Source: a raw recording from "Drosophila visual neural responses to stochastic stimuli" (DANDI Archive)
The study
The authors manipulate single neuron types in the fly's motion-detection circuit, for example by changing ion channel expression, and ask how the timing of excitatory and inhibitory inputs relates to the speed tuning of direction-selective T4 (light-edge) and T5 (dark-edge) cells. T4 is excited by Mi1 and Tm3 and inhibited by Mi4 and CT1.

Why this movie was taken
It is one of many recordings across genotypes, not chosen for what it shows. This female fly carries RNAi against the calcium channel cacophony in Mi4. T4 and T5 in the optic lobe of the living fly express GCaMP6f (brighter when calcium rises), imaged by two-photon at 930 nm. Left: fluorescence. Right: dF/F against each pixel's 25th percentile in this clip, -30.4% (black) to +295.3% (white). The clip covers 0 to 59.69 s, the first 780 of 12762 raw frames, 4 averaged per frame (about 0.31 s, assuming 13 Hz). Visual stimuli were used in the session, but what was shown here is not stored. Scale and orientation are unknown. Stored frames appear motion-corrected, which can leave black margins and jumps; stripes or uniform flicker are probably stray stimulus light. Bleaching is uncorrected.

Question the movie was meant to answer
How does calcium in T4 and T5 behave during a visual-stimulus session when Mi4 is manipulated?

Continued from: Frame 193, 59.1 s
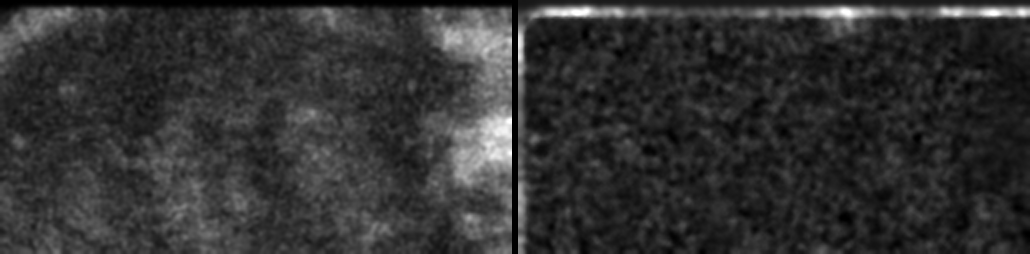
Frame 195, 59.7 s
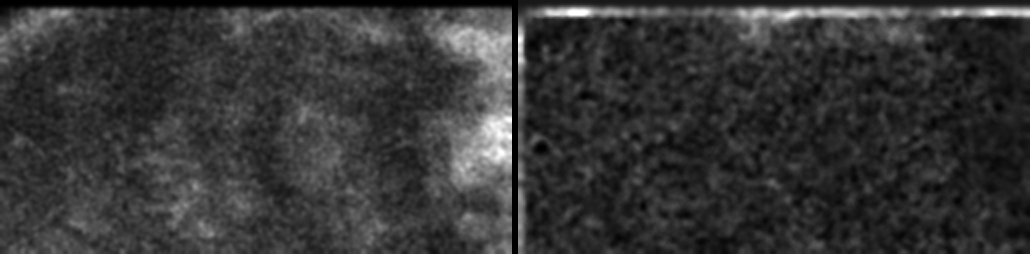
Groups of T4 and/or T5 processes along the neuropil's upper limit now respond, probably to a light edge entering their receptive fields, as the stray stimulus light keeps rising to about 18% in median dF/F. At 59.4 s the first patch is still raised while a weaker stretch appears beside it, on the side away from the bright mass. By 59.7 s that stretch is a stronger, partly hooked patch, the original site has dimmed, and a fainter patch rises on its other side, toward the mass. GCaMP6f brightens at matching places.

The two flanking patches lie at the border sites that rose together at 10.8 s, at the start of the first sequence. That repeat makes calcium much more likely than movement, and suggests the same kind of stimulus is beginning again. Their simultaneous rise need not mean two stimuli: one edge could reach two separate layers or sets of columns at once.

A dark spot at the lower punctum's site shows that the tissue still moves, so some contribution from processes carried in across the border remains possible. The clip ends before any advance or recovery, and without cell identity or a control fly, Mi4's contribution stays unresolved.

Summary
T4 and T5 detect moving light and dark edges by combining inputs offset in space and time. For T4, Mi1 and Tm3 excite while Mi4 and CT1 inhibit; cacophony RNAi should weaken Mi4's release. A smooth, field-wide rise and fall that adds nearly equal signal to dim and bright tissue is probably stray stimulus light, and serves as a rough clock: brighter from about 9 to 12 s, steady to 20 s, dark by 25 s, brighter from 33.5 to 38 s, steady to 45 s, dark by 49.5 s, and brightening again from 57.5 s. Five other flies show the same time course.

GCaMP6f shows T4 and/or T5 quiet under steady light and briefly active during each brightening. From 10.8 to 12.9 s neighbouring processes activated in succession; one cluster exceeded the top of the dF/F scale at 12.0 s and a second at 12.6 s, with local activity back to rest by 14.2 s. From 33.5 to 35.7 s a weaker sequence ran in roughly the opposite order. From 58.5 s patches rose at the upper border, two of them where the first sequence had begun, so calcium is more likely than movement. Darkening brought no ordered response. Weak streaks near 25 to 28.5 s and 51 to 53 s brightened together with one lobe of the bright mass and may be focus.

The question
Partly. In this plane, T4 and/or T5 processes responded in small groups, in sequence, with fast recovery and no lasting plateau, and the timing with brightening favours T4, which signals moving brightness increments (PMC5582866). The clearest evidence is at 11.4 to 12.9 s and 34.2 to 35.7 s; rest under steady light is clear at 15 to 20 s and 39 to 45 s. Weakened Mi4 release did not produce obvious sustained activity here, but CT1 or incomplete knockdown could explain that. The movie does not answer what the Mi4 manipulation changed: edge direction and speed are not recorded, T4 cannot be separated from T5, there is no unmanipulated control fly, and averaged frames are too coarse for speed tuning.

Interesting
1. The two sequences ran in roughly opposite orders, both during brightening, and the second was weaker. Light edges moving in opposite directions probably drove differently tuned T4 cells, or the plane cut the second group less centrally. I am confident of the order and its timing, not the cause. Edges of known direction, repeated across depths, would test it.

2. This plane answered brightening but gave no ordered response to either darkening, although other flies, including two with the same knockdown, respond near 24 to 26 s and 46 to 48 s. T5 may lie outside the plane, or its receptive fields may have been missed. I am confident of the difference, unsure of the reason. Imaging neighbouring depths with light and dark edges would help.

3. The upper lobe of the bright mass brightened slowly twice, around or after each darkening, while the lower lobe did not. It may contain cell bodies or dense processes with slow calcium, or a local tilt may have brought it into focus. My confidence in either is low. A structural marker imaged alongside GCaMP6f could distinguish them.

